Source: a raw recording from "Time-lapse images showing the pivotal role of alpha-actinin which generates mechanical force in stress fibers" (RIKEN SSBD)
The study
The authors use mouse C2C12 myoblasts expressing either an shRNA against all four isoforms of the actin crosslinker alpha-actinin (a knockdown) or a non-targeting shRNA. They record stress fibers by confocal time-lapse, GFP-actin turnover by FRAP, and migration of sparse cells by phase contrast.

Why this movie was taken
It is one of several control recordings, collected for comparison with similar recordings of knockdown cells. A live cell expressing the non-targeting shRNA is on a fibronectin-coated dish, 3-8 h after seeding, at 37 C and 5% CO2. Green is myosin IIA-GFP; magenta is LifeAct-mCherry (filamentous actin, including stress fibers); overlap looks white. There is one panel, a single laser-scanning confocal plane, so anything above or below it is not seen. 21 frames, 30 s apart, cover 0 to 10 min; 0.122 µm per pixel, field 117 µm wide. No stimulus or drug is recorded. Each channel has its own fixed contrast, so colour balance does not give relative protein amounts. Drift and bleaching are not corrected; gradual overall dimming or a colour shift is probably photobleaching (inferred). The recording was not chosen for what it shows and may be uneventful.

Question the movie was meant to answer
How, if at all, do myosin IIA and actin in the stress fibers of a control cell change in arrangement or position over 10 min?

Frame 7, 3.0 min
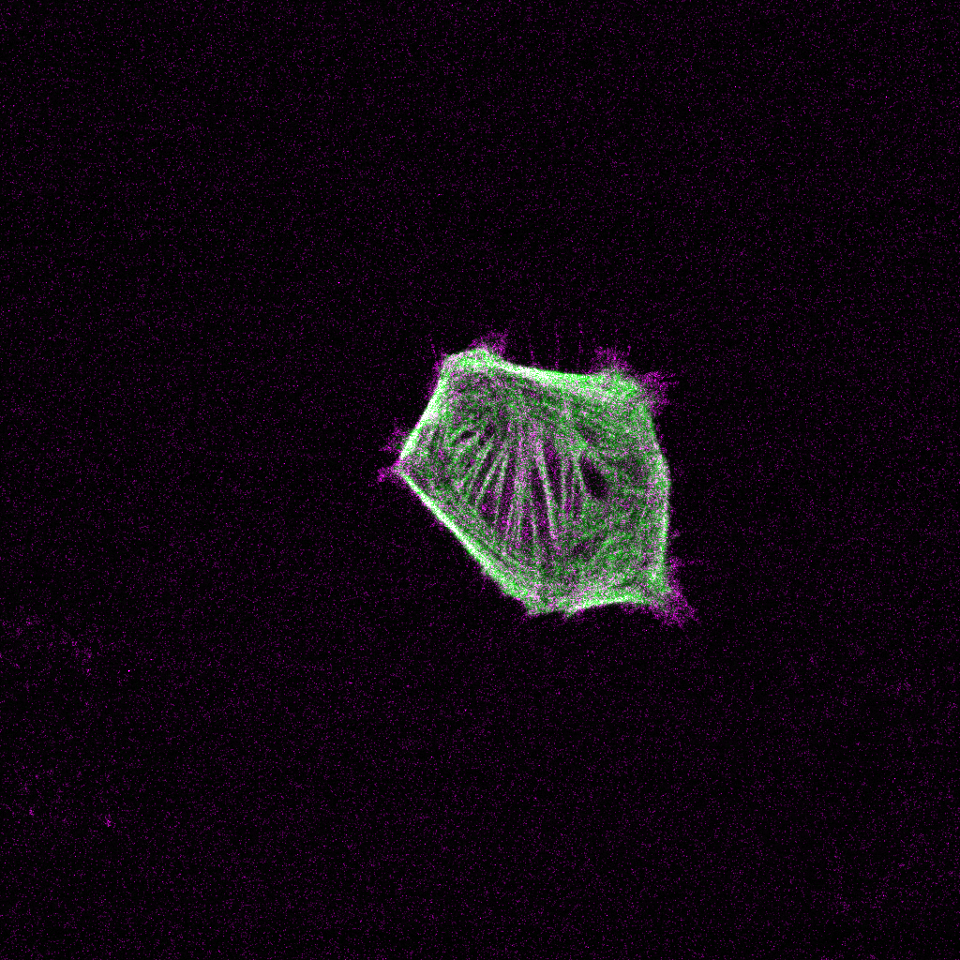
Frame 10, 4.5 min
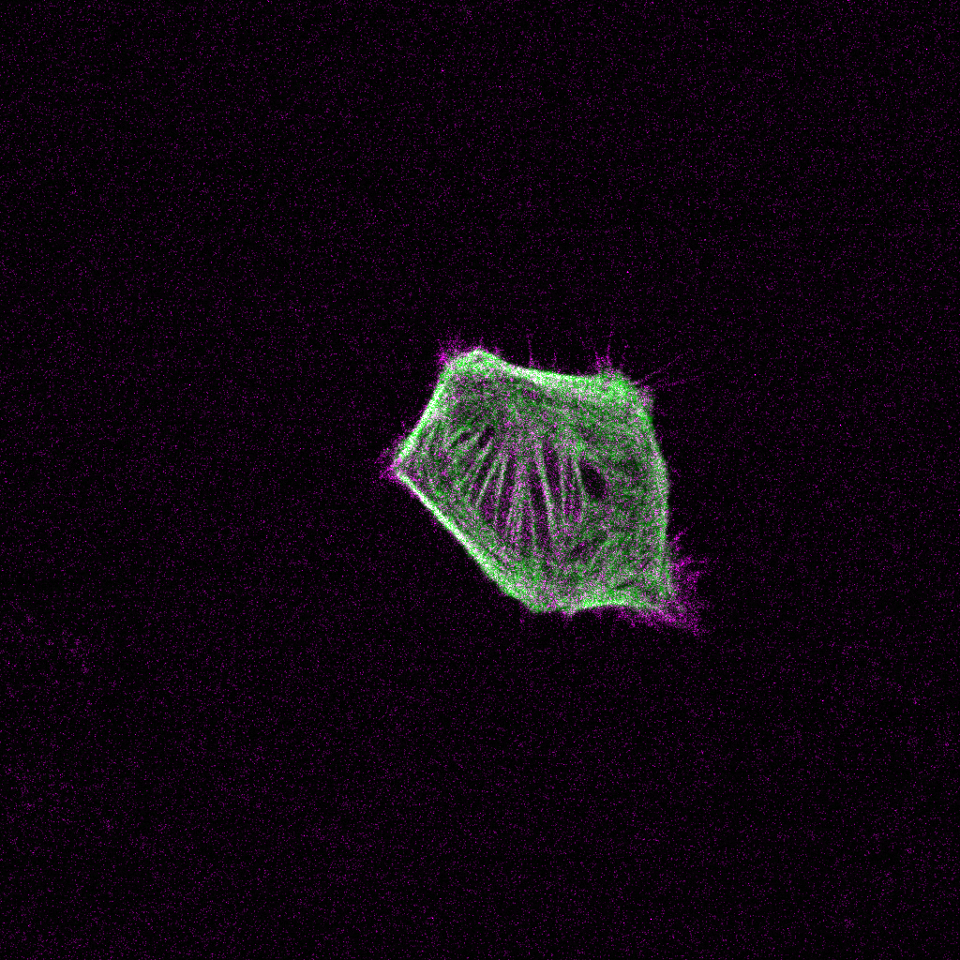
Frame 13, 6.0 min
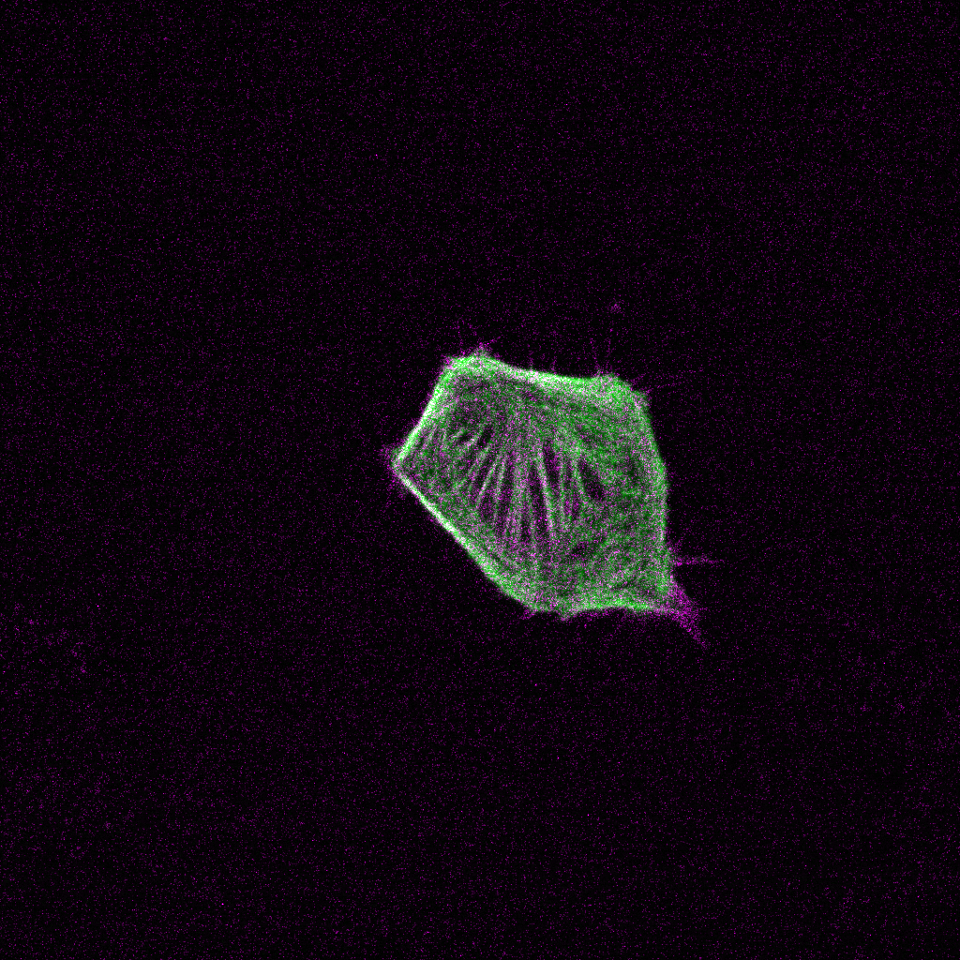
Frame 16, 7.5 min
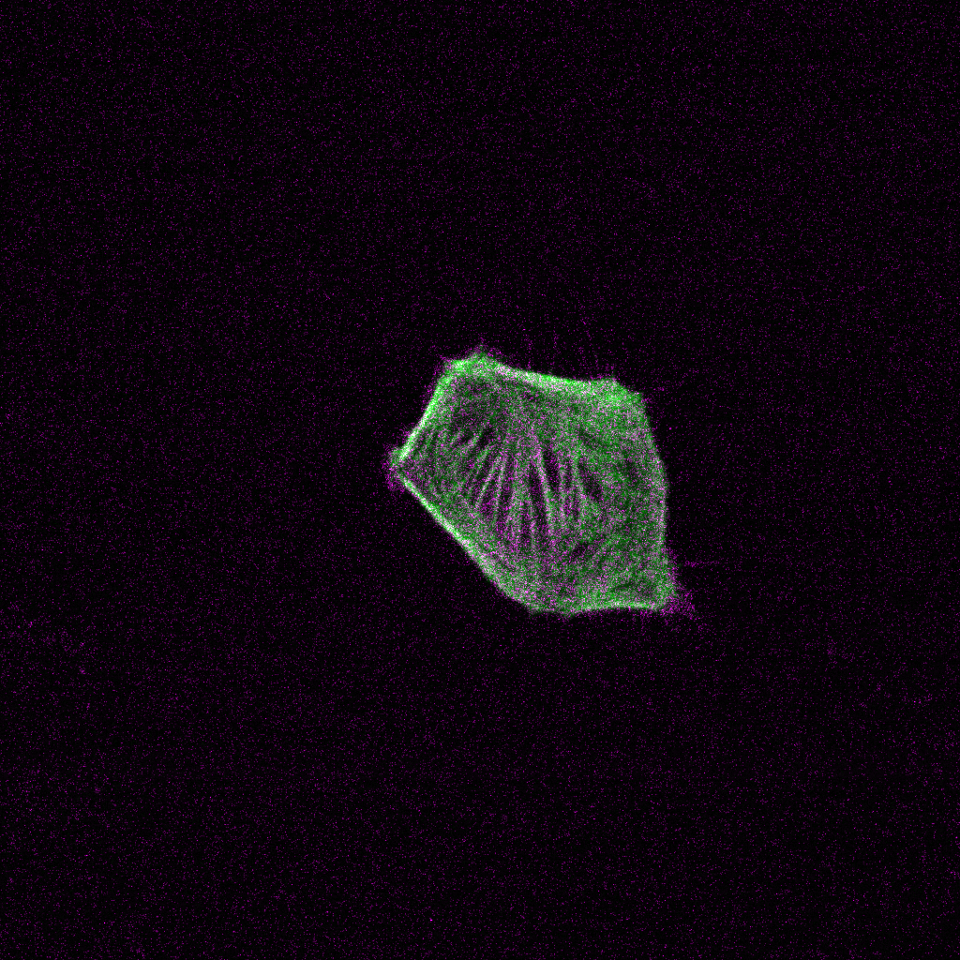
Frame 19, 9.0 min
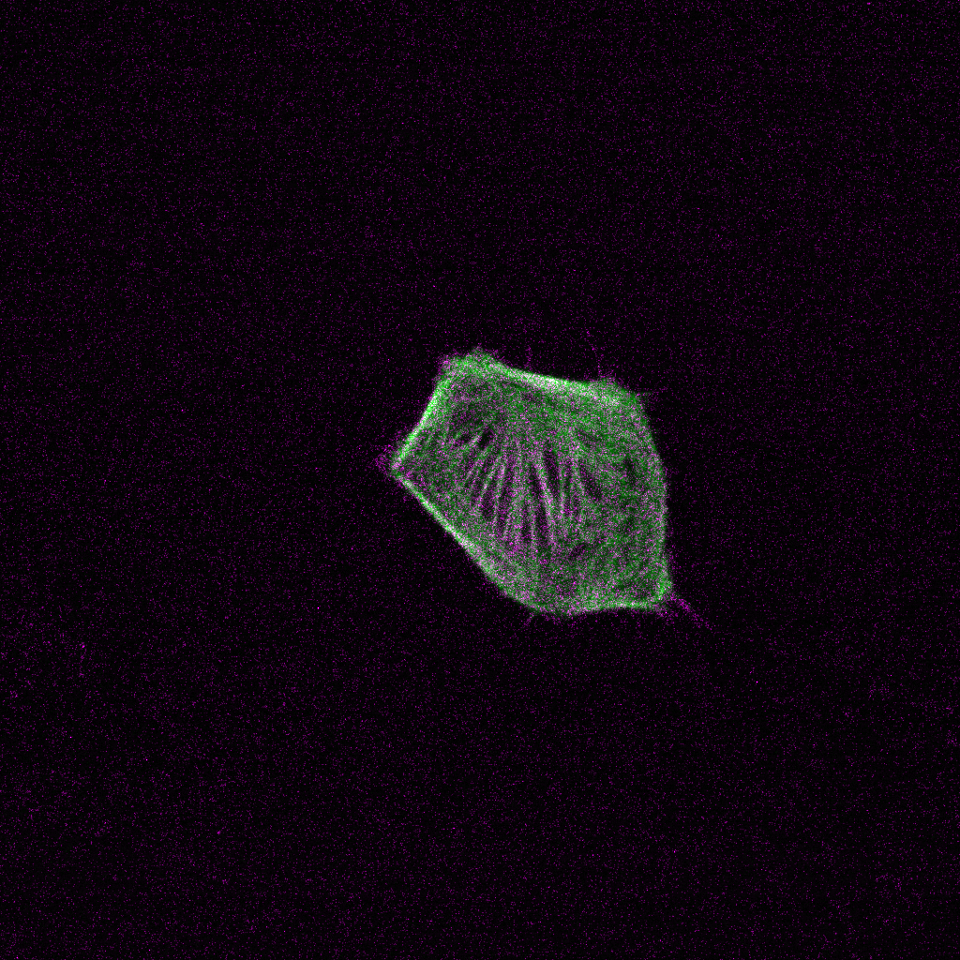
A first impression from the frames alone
A contractile edge cable steps outward beside a transient sheet and mostly stays there after the sheet withdraws. Seen: as the LifeAct-rich sheet expands at about 3-4.5 min, the neighbouring concave cable flattens by roughly 0.5-1 µm. It mostly keeps that position when the sheet thins to a tail and disappears. Established: the curvature of a concave edge reflects line tension, surface tension and the spacing of its anchors. Inference: a short-lived protrusion could leave a lasting change in frame shape through a new adhesion or a locally changed tension, like a ratchet. The background does not mention such retention.

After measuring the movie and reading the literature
Cell edge cable advances with a brief sheet
In one control muscle-precursor cell, a contractile cable at the cell's edge moved outward by about 0.4 micrometres while a thin sheet spread beside it, and its middle was still there in the two minutes filmed after the sheet had shrunk back; whether the sheet caused this is unknown.

Tests the causal claim needs come first. An adhesion marker, traction measurement and many sheet events in many cells are all missing, and the source paper was not opened. The cross-movie scan failed its own positive control, so repeat frequency is unknown. What follows rests on one event in one cell, with no comparable event in five other movies.

The lower-right corner of this control myoblast sends out a LifeAct-rich, myosin-poor sheet that grows from about 15 to 44 µm² between frames 6 and 9 and is near baseline by frame 17. The bottom cable moves outward meanwhile: 5-6 px in the lab frame, well above scatter, in edge, gradient and intensity-peak measures. The interior also slid about 2.3 px. Corrected for that, the step is about 0.4 µm at mid-cable and peaks at 0.74 µm beside the sheet. The sheet-free lower-left cable, treated identically, moved 0.04 µm. Sharpness was steady during the step.

Two parts of the first description fail. The cable hardly flattens (0.15 µm of sag); its right end swings outward and the rest follows leftward. Retention is uneven: mid-cable keeps about 87%, the part beside the sheet half, the lower-right flank about 28%. It is seen for only about 2 min after the sheet reaches baseline, in fading images.

The ratchet cannot be decided. For it: the step is local, begins at the sheet corner, coincides with growth and partly outlasts the sheet. Against it: cable motion is as early as sheet growth, two of three ruffling regions in this cell moved inward (0.43 and 0.94 µm), and sheet-free positions moved outward more than 0.3 µm in 10-38% of samples in three other movies. An arc at the sheet base and thinning of the myosin band suggest some rebuilding of the cable.

Could the recording have made it? It is one confocal plane, so sheet parts lifting out of plane would look withdrawn; area could be underestimated late. Channel-wise contrast and downsizing cannot move an edge by 3-6 px. Drift could account for up to about 40% and is removed approximately. Frames are not averaged or excerpted as far as the record says.

The nearest paper opened describes edge extension by lamellipodium protrusion, new adhesions and advance of the contractile lamellum (PMC2535565); cycling lamellipodia also mature adhesions tied to new circumferential fibres (PMC4167701). What is left is one measured example of partial retention. I judge it ordinary stepwise consolidation, or a side effect of the cell's wider movement.

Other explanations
(a) Sheet and cable shift are two outcomes of one cause, such as net cell movement or local loss of tension: about 35%. For: top, right and upper-right edges moved inward 0.4-0.9 µm in the same 10 min; cable motion is as early as sheet growth; the myosin band thins. Against: the step is confined to about frames 7-12 and to the sheet's neighbourhood while other edges move gradually.
(b) Stage drift or focus as the full cause: about 5%. Common shift explains up to about 2.3 px of the 5-6 px. Against: the lower-left cable and the internal slit leave about 0.4 µm unexplained; sharpness is steady during the step. Without a fiducial the absolute value is uncertain by at least about 0.1 µm.
(c) A sheet-driven mechanical ratchet distinct from known consolidation: about 5%; not testable here.
Compatible with any of these: replacement, a new bundle at the sheet base while the old one dissolves (about 35% as a contributor). For: an arc at the sheet base in frames 11-13, thinning inner band. Against: at x=610-625 the peak shifts continuously.

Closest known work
Nearest, opened: PMC2535565 (Alexandrova 2008). Edge extension proceeds through lamellipodium protrusion, new focal adhesions, advance of the lamellum and protrusion from the new base; adhesions form during advance and temporary retraction. Same: stepwise advance of the contractile zone with a transient sheet. Differs: fibroblasts, adhesions and flow imaged; the passages read do not follow a concave edge cable after sheet withdrawal.
PMC4167701 (Hu 2014; opened): filopodial shaft adhesions mature where the lamellipodium cycles and then colocalise with newly assembled circumferential stress fibres. Differs: integrin imaging; no cable displacement in the passages read.
PMC2910478 (opened): filopodia link protrusion, myosin II and arc assembly. Differs: melanoma cells, no cable retention in the passages read.
PMC10482382 (opened): actin cables at concave edges, adhesions at convex ones. Differs: epithelial colonies and a model.
PMC3646481 (Burnette 2011): not available, a lead only.
Left as new: only the measured partial retention of one established concave cable in one C2C12 cell.

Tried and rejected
Whole-box registration as drift (6.35 px in y; it follows the retracting top edge; taken at face value it would cancel the step). LifeAct half-maximum edge as cable position (confounded by the sheet). Debris as fiducial (correlation 0.26-0.51, spots probably mobile). Sag as the main measure (change near baseline variation, frame 19 fit fails). Automatic scan across movies (fails its positive control, edge-tracing jumps).

